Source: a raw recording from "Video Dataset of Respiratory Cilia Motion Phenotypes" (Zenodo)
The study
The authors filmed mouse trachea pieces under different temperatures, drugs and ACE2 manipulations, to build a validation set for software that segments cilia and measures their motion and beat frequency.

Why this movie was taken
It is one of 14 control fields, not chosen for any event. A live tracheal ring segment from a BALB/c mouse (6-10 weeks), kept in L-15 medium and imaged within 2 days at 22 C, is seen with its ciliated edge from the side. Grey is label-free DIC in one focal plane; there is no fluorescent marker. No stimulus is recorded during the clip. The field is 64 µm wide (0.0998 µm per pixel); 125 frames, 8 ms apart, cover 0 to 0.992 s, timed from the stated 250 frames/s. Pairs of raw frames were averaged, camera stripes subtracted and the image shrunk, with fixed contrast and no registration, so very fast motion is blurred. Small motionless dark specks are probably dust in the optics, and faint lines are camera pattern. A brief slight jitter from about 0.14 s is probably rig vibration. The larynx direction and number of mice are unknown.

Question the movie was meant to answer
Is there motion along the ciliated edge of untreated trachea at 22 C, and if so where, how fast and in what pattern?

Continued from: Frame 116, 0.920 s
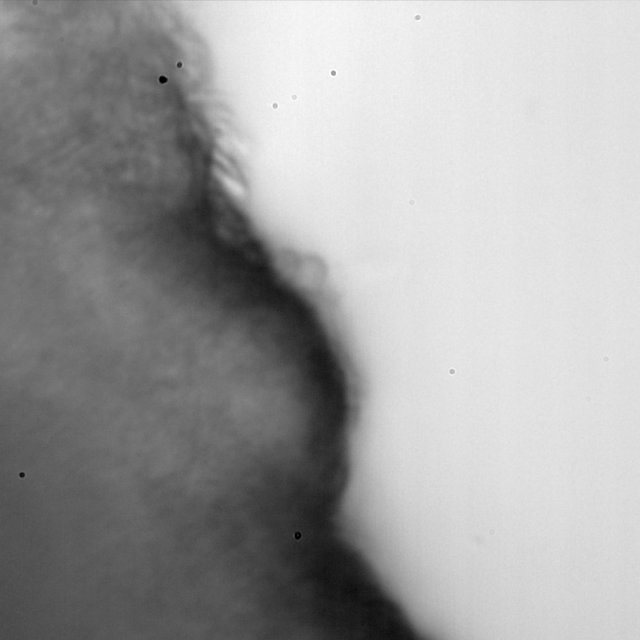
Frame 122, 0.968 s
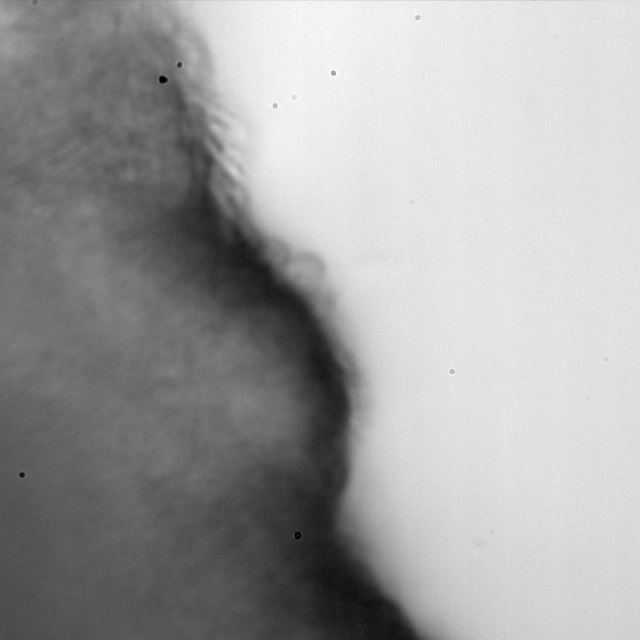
The upper-flank cilia collapse from their aligned sweep and realign within about 50 ms, so beating persists to almost the end of the clip. The oblique bands curl up by 0.936 s and give way to a faint, mottled layer at 0.944 s. A bright gap crossed by a dark strand then opens nearer the paired bodies at 0.952 s. By 0.960-0.968 s slanting strands have re-formed slightly higher on the flank, while cilia closer to the bodies remain short, curved and spotty. Bending therefore stays staggered along the edge, though no wave direction is secure on this flank.

Because bands return after only 0.04-0.05 s, and slightly higher on the flank, neighbouring tufts must contribute to them, so single poses cannot time the beat. Repeats of the whole pattern are safer: about 4 Hz for the upper flank and 5-6 Hz for the lower tuft.

The paired bodies become more distinct, with a deeper notch as the inner one narrows, again deforming without detaching. Projections on the next bulge change subtly. The lowest stretch dips darker near 0.936 s and brightens again by about 0.968 s, still beating softly.

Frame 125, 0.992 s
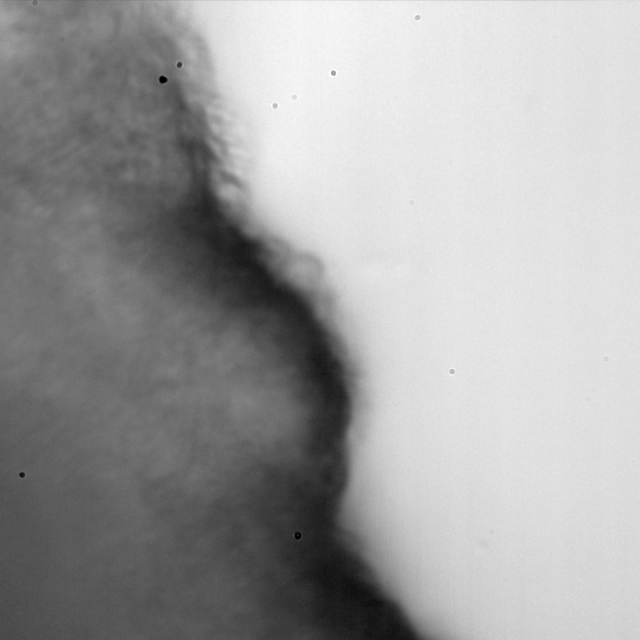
The upper-flank cilia are still beating as the clip ends, passing from an aligned sweep into another staggered bend. The slanting strands hold their shape until 0.976 s, then break into shorter pieces by 0.984 s. By 0.992 s the lower tuft has a dark, oblique strand over a bright gap, while cilia above form a row of short filaments tilted into the lumen. Neighbouring groups beat at different rates, so these mixed poses need not be a metachronal wave.

The paired bodies stay attached; the notch between them becomes shallower as the inner outline broadens, again fitting soft blebs or domes. The faint streak off the outer body now reaches about 6 µm into the lumen. Projections on the next bulge blur slightly.

Over nearly one second, this untreated epithelium sustains beating all along the edge in view: about 4 Hz on the upper flank, 5-6 Hz in the lower tuft and on the bulge, and 7-9 Hz on the lowest stretch. That last stretch looks quiet only because its cilia are out of focus and low in contrast. Isolated mouse trachea in the same kind of medium averages about 12.6 Hz at 22-24 C (PMC4199259), so this field is slow.

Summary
In mouse trachea, multiciliated cells move fluid and mucus because dyneins slide the microtubule doublets of each axoneme and bend the cilium. Here that machinery runs throughout 0-0.992 s without a recorded stimulus. The upper-flank cilia change from an arch over a clear gap (0 s) to strands along the surface (0.040 s), then draw back into oblique bands (0.088 s). Similar poses recur: near-parallel strands (0.232 s), dark spots beside a gap (0.464 s), a low mottled layer (0.736 s) and another strand over a gap at the end. Their order and spacing vary, probably because tufts overlap and cilia leave the focal plane. Neighbouring groups often hold different poses at once and beat at different rates. Two attached rounded bodies nod and recover about every 0.16 s, probably as soft blebs or apical domes pushed by cilia or flow. Projections on the next bulge beat with a similar period. The lowest stretch and the cleft above it show no sharp cilia, yet their soft edge lightens and darkens throughout (light near 0.10, 0.25, 0.39, 0.50 and 0.80 s), as out-of-focus beating cilia would make it.

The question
Yes: motion runs along the whole ciliated edge in view, strongest in contrast on the lower part of the upper flank (0-0.088, 0.464-0.512 and 0.920-0.992 s) and weakest on the lowest stretch, while deeper tissue stays nearly still. Measured repeats give about 4 Hz on the upper flank (0.26 s), 5-6 Hz in the lower tuft and on the bulge (0.18 s), and 7-9 Hz on the lowest stretch (0.11-0.14 s). The farthest upper part changes mainly at 2-3 Hz. The lower tuft also repeats weakly at 0.09 s, so an 11 Hz component, or similar poses on both strokes, remains possible. One second holds only a few cycles, so each rate is approximate. They lie below the 12.6 Hz average reported for mouse trachea at 22-24 C (PMC4199259); the cause is unknown. The pattern is back-and-forth and patchy. Different rates on the upper flank argue against a single metachronal wave there. On the lowest stretch, timing lags progressively away from the cleft over about 6 µm, which could be a local travelling wave, but the coherence is low. One speck in the medium drifts away from the lowest stretch at about 8 µm/s; neither transport along the surface nor effective-stroke direction is established.

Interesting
1. The inner of the paired bodies rises by up to about half a micrometre near 0.02, 0.18, 0.34 and 0.49 s, then less regularly. This 6 Hz rhythm matches the bulge better than the upper flank, so nearby cilia or flow probably drive it. They could be membrane blebs, secretory domes or loosening cells; I am confident of the motion but not of their identity. Membrane and secretory-cell labels, with annexin V for damage, could distinguish these; pausing the cilia would test the drive.

2. From about 0.39 s a faint, blurred streak appears off the outer body and lengthens to about 6 µm by the end, its tip advancing at roughly 8 µm/s. It may be mucus, shed membrane or debris carried by cilia-driven flow. Confidence is high that it appears, low in what it is. Tracer beads and a mucin label would test this.

3. Beat rate differs along only 64 µm of one edge, from about 4 Hz on the upper flank to 7-9 Hz on the lowest stretch. Cells may differ in ATP supply, signalling, mechanical load or damage from dissection. Confidence in the difference is moderate, in its cause low. Longer recordings at several focal planes, then acetylated-tubulin staining of the same edge, would test whether it persists and whether cilia density explains it.

